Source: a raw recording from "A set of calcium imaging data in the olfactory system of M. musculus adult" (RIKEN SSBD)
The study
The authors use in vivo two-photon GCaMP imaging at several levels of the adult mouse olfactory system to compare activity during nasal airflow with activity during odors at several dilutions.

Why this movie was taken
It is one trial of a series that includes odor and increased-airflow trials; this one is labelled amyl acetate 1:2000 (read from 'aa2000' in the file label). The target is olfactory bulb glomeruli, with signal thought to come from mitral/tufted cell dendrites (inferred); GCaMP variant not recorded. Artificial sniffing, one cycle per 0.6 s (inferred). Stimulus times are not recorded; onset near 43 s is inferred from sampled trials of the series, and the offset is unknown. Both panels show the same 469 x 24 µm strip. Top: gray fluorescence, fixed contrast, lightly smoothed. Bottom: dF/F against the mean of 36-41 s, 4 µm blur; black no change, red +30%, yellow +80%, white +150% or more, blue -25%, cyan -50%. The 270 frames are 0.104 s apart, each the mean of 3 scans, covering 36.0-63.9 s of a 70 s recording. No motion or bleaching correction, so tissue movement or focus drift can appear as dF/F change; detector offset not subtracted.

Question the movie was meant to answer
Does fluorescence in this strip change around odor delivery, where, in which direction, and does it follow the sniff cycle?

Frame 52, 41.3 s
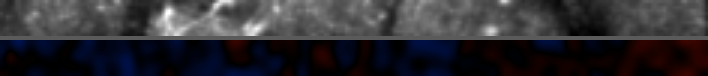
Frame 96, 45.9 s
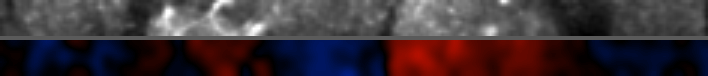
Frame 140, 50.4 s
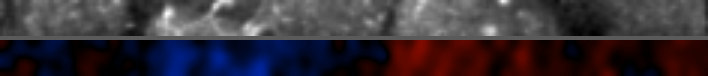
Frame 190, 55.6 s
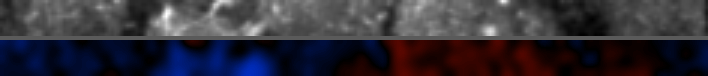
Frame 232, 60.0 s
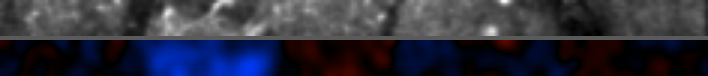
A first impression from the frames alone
During odor, glomeruli that are not excited peak later in the sniff cycle. The notes' measurements put the bright-dendrite territory nearly 0.2 s later in the 0.6 s cycle during odor and the adjacent neuropil about 0.1 s later. The far end keeps its phase, and both shifts reverse after odor. The airflow trial shows only about 0.05 s. A timing change without excitation could be a second form of odor coding: early-phase inhibition from the active glomerulus could trim the first part of each airflow response, or odor could delay these glomeruli's own receptor input (inference). Bleaching or slow drift would not move phase in some glomeruli and spare another. GCaMP kinetics and 0.104 s sampling limit precision, and this is one trial.

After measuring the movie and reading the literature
Odor delays sniff rhythm in some unexcited glomeruli
In one odor trial, two of four unexcited regions of the mouse olfactory bulb brightened 0.11-0.16 s later in each 0.6 s sniff cycle, while the other two kept time or nearly so, and a single increased-airflow trial gave much smaller delays.

This is one odor trial set against one airflow trial. No second odor trial, dilution or blank could be tested, and no cause was tested.

Each breath of plain air makes these glomeruli brighten and dim with a period of 0.600 s. During amyl acetate, glomerulus D is excited. Of the four other regions, two shift strongly. The bright-dendrite territory (B) moves 163 ms later [139-186] and the neuropil between B and D (C) 112 ms [84-143]. The far end moves 16 ms. The left glomerulus, also unexcited, moves 7 ms, within error. By cycle, B is more than 60 ms late in 18 of 18 odor cycles and C in 15 of 18, against 1 and 0 of 12 before odor. C returns in all 11 later cycles, but B is still late in 8 of 11. Part of B's shift may therefore be drift or a lasting change; measured against the post-odor period it is 93 ms.

Processing is an unlikely source. Simulated three-scan averaging gives at most 34 ms, and moving region edges leaves B at 143-172 ms. Motion regression leaves 136 and 99 ms. Leaked light from D would pull phase earlier. Positive mixing with neighbours fails for B but is not firmly excluded for C. Increased airflow gives 47 ms in B and 38 ms in C, though B is weakly locked there; the odor excess is 103 and 71 ms.

The first reader's interpretation is partly supported. B dips briefly at onset, but its sustained level is not below a pre-to-post line; C's is, by 7%. B's change exceeds its entire original rhythm, so a later component is added there; this does not hold for C. The change troughs 73 ms (B) and 53 ms (C) before D's added signal peaks, which speaks mildly against inhibition following D. Altered receptor input and bulb inhibition remain about equally likely, and mixed cell timing within B is open because the shift is uneven there.

The phenomenon is of a known kind: mitral/tufted cells that hold their rate but move their spikes within the breath (PMC3260228). The probable source paper could not be opened; its title is 'Mechanosensory-based phase coding of odor identity in the olfactory bulb'. Only the selective delay in some unexcited territories might go beyond it. A test is the unbinned scans across all dilutions and blanks, with receptor-input imaging of the same glomeruli.

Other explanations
1. Motion or focus (about 5%; more for B's residual 70 ms). For: mean shift about 0.5 px by odor time; post-odor 0.6 s motion rises to 0.17-0.25 px in this trial. Against: pre and odor motion amplitudes are alike; regression changes little; A, D, E barely move.
2. Light bleeding from D (about 3%). Against: adding D pulls phase earlier; subtracting 10-30% of D increases the shift.
3. Positive mixing with neighbours: fails for B (56% residual). For C it fits less badly (20% residual, from A alone, which does not adjoin C), so it is not firmly excluded there.
4. Mixed cell timing within B/C, early cells suppressed and late ones unmasked (about 40%, compatible with the best reading). For: medians 114-181 ms within B, bright pixels 123 and dim 228 ms, gradient across C. Not resolvable here.
5. Airflow change at odor onset (about 10% as full cause). For: B, C, E lag by 38-47 ms in airflow. Against: it cannot give +163 in B with +16 in E.
6. Slow drift (<3% for C, which reverses; about 20% for part of B's shift).
7. Averaging, 2D strip, display conversion (<3%): false shifts at most 34 ms. A tissue strip cannot exclude signal from other depths.

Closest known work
Nearest opened: PMC3260228: most M/T cells in awake mice keep their rate but redistribute spikes within the breathing cycle during odor. Same: timing change without net excitation. Differs: spikes, awake free breathing, no glomerular map, no airflow comparison. Left as possibly new: a selective delay in some unexcited territories beside an excited glomerulus.
Iwata et al. 2017 Neuron (not opened): probable source; title names phase coding of odor identity.
PMC7378796 (opened): sniff-locking of OSN, mitral and tufted signals; mitral cells use phase advance in excitatory responses, whereas here unexcited territories are delayed.
PMC8059884 (opened): M/T suppression nearly always accompanied by suppressed glutamate input; bears on mechanism.
PMC12236928 (opened): early glomeruli drive inhibition that suppresses later-activated outputs; similar idea, different measure.
PMC6597857 (opened): inhalation-linked latency diversity and suppression; clean-air responses rare.

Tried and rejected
Rejected as full cause: motion, D bleed-through, sampling/averaging, region edges, display saturation and duplicate frames. Neighbour mixing: rejected for B, not firmly for C. Narrowed: 'unexcited glomeruli' to 2 of 4 regions; full reversal to C only; sustained suppression dropped for B; 'later component added' kept for B only. One motion script failed and was redone; two searches were refused and an id lookup failed.

